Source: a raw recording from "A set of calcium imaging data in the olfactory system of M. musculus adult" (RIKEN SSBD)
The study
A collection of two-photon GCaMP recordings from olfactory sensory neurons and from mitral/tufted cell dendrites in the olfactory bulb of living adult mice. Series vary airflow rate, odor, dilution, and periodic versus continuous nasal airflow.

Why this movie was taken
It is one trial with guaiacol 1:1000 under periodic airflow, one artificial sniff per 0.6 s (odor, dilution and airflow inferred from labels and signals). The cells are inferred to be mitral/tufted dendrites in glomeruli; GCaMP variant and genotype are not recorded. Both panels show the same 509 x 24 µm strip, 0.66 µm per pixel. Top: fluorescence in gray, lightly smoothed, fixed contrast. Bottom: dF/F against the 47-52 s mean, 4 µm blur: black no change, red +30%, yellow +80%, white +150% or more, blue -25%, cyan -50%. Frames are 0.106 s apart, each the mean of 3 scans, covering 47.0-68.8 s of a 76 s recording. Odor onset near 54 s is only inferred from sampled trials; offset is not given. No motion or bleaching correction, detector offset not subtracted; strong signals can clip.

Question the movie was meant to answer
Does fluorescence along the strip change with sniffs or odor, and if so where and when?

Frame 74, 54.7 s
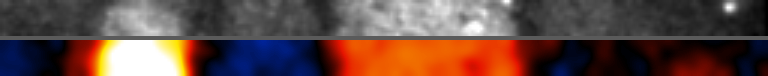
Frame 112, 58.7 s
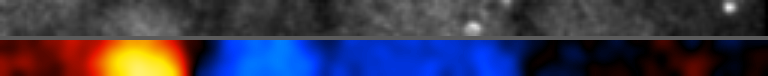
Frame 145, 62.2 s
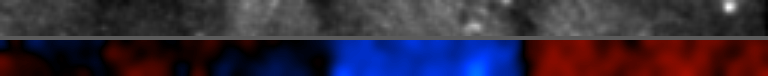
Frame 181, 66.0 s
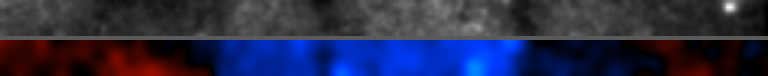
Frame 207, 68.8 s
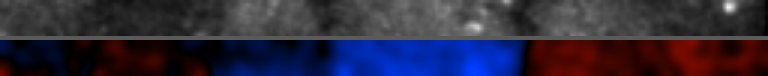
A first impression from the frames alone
A quiet glomerulus nearly falls silent after guaiacol, then regains growing sniff-locked responses. Seen: before odor this territory varies by no more than about 5%. After the large response collapses, its peaks sink to about 8-9% near 63-64.5 s, then grow to about 20% by 66 s and 25% by 68.8 s, returning to baseline between sniffs. The kymograph shows the late stripes strengthening while the troughs stay dark. The late response fills much the same territory as the guaiacol response, is strongest in the same part, and leads the central tufts as that response did, which argues against stray light from neighbors. Earlier notes report the same regrowth in a second trial with the same label. Inference: simple odor washout should only decline, so sensory neurons may be recovering from adaptation while guaiacol lingers, or their airflow sensitivity may be raised after strong drive. The second trial starting quiet means any such gain fades between trials.

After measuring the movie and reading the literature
Odor-driven glomerulus goes quiet, then rhythmically returns
In two of two guaiacol trials on one strip of one mouse's smell center, a glomerulus that barely followed the artificial sniffs before the odor responded hugely, nearly fell quiet, and within about four seconds regained sniff-locked pulses about three times their pre-odor size, for an unknown reason.

What is missing comes first. No blank, other-odor or airflow trial, odor measurement or stimulus clock was available, so the cause is untested. The claim covers one glomerulus in two of two guaiacol trials.

Before odor this glomerulus hardly follows the artificial sniffs. Guaiacol drives it strongly, and afterward its peaks collapse to 0.077 (trial 71) and 0.052 (trial 72) at about 63 s, then return to 0.22-0.24 and 0.22-0.26. Fitted sniff amplitude rises from about 0.10 in the quiet interval to 0.21-0.27 late, with bootstrap intervals clear of baseline (0.06-0.09) in both trials. Growth levels off after about 66.3 s, and the quiet interval is a return to about baseline, not below it.

The signal belongs to the glomerulus. Of 24 windows along the strip, two more than double their baseline amplitude, in each trial, and both lie in it. The change matches the guaiacol map (r 0.93, 0.95) and survives subtraction of neighbors without lateral drift. Before odor the weak signal lags the central tufts; during odor and late it leads them. Averaging frames against the sniff rhythm cannot create the rise: a constant wave resampled at the same times stays between 0.17 and 0.26. The gray panel shows it too. The percentage is enlarged by a dim baseline, but the time course is not.

Simple odor washout should only decline. I favor lingering guaiacol becoming effective as sensitivity recovers (about 40%), because place and late phase are those of the odor response. Several measurements cut against it. The strip does not end in the guaiacol pattern (cosine -0.28, -0.26), and the mid-to-late change fits return to baseline (0.78, 0.76) better than odor (0.60, 0.32), although the latter values are positive. Peaks hardly adapt during odor. Matching timing across trials also fits a delivery event (about 27%); the gradual rise argues mildly against a strong second pulse. A true gain in airflow responsiveness (about 20%) is the interesting alternative. The central tufts regain amplitude at the same time, so wider circuit recovery may contribute, but G is lowest when those tufts are most depressed.

The source paper was not found and no figure could be seen. The nearest paper opened, PMC13066794, reports inverted post-odor activity in mitral/tufted glomeruli, with ON responders suppressed. OFF glomeruli are rare (PMC3578271) and habituation recovers over minutes (PMC4585128). What remains unreported in the passages read is same-sign, sniff-locked regrowth in a driven glomerulus. The odor-afterimage paper could not be opened. The observation is solid; its cause may be mundane.

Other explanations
1. Delivery event (valve, leak, unrecorded second pulse), about 27%. For: near-identical timing in both trials, a start about 9-10 s after odor arrival, a plateau, no stimulus record. Against: gradual over about four sniffs, while the main onset is complete within one; the final strip pattern is not guaiacol-like. A weak pulse or another odor remains possible.

2. Raised airflow or sniff sensitivity after strong drive, in sensory neurons or bulb, masked first by post-odor depression, about 20%. For: only G exceeds its baseline (2 of 24 windows per trial, both in G), and G starts quiet again in the next-numbered trial. Against: no blank or airflow test; the odor-like phase is equally expected of trace odor; the interval and order of the two trials are unrecorded.

3. Release from lateral inhibition or a wider circuit recovery, about 10%. For: central tufts regain amplitude as G grows, and the narrow neighbor's rebound fades (mean +0.06 to -0.02). Against: G is lowest when the central tufts are most depressed, and G was quiet before odor with neighbors near the same levels.

4. Stray light, motion, focus, bleaching, sampling or display, about 3%. Drift is at most about 0.02 um, and after neighbor subtraction complete late sniffs keep 0.17-0.23 peak-to-trough against 0.03-0.04 at baseline. The bead changes brightness by up to 13%, largest in the mid interval, so a small focus change is not ruled out, but it does not follow the late rise. A constant wave resampled at the real frame times varies only 0.17-0.24 and 0.22-0.26 per sniff, so 0.106 s averaging cannot turn it into a rise from 0.08 to 0.24. The gray panel shows the rise (0.025 to 0.059 and 0.029 to 0.067). Dividing by a dim baseline enlarges the percentage but not the time course.

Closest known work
Nearest opened: PMC13066794 (passages). Mitral/tufted glomerular dendrites in awake mice, 5 s odors verified by photoionization detector. Same: activity altered for many seconds after odor. Differs: ON responders are suppressed afterward and the pattern is inverted. Left as new: an ON glomerulus that quiets and then regrows sniff-locked signal of the same sign, with a similar phase.

PMC3578271 (passages opened): OFF responses at offset, about 2% of responding glomerular regions. Differs: offset transients, not delayed regrowth in an ON glomerulus.

PMC4585128 (passages opened): habituation after a 30 s odor attributed to sensory-neuron adaptation, recovering over minutes. Differs: opposite sign, slower, probed with new pulses.

PMC5719977 (opened): adaptation to background odor by its abstract; the passages returned showed no matching regrowth.

PMC3761593 (odor afterimage): could not be opened, an untested lead.

PMC6397952 (abstract only): responses to concentration change between inhalations.

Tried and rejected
- Neighbor stray light: rejected by regression, spatial profile and phase reversal relative to the central tufts.
- Lateral drift: rejected.
- Frame sampling against the 0.6 s sniff: rejected by resampling a constant wave.
- Clipped color scale: rejected; late values are below the clip and the gray panel agrees.
- Continued growth to the end: not supported.
- Return of the guaiacol pattern across the strip: not supported as an end state, but the mid-to-late change is not independent of it (cosine 0.60, 0.32).
- 'Only G grows': rejected; central tufts grow too, without exceeding baseline.
- Gray-panel ratios were not used as absolute dF/F, because the contrast floor inflates them. The irregular right edge (R2) was not interpreted.

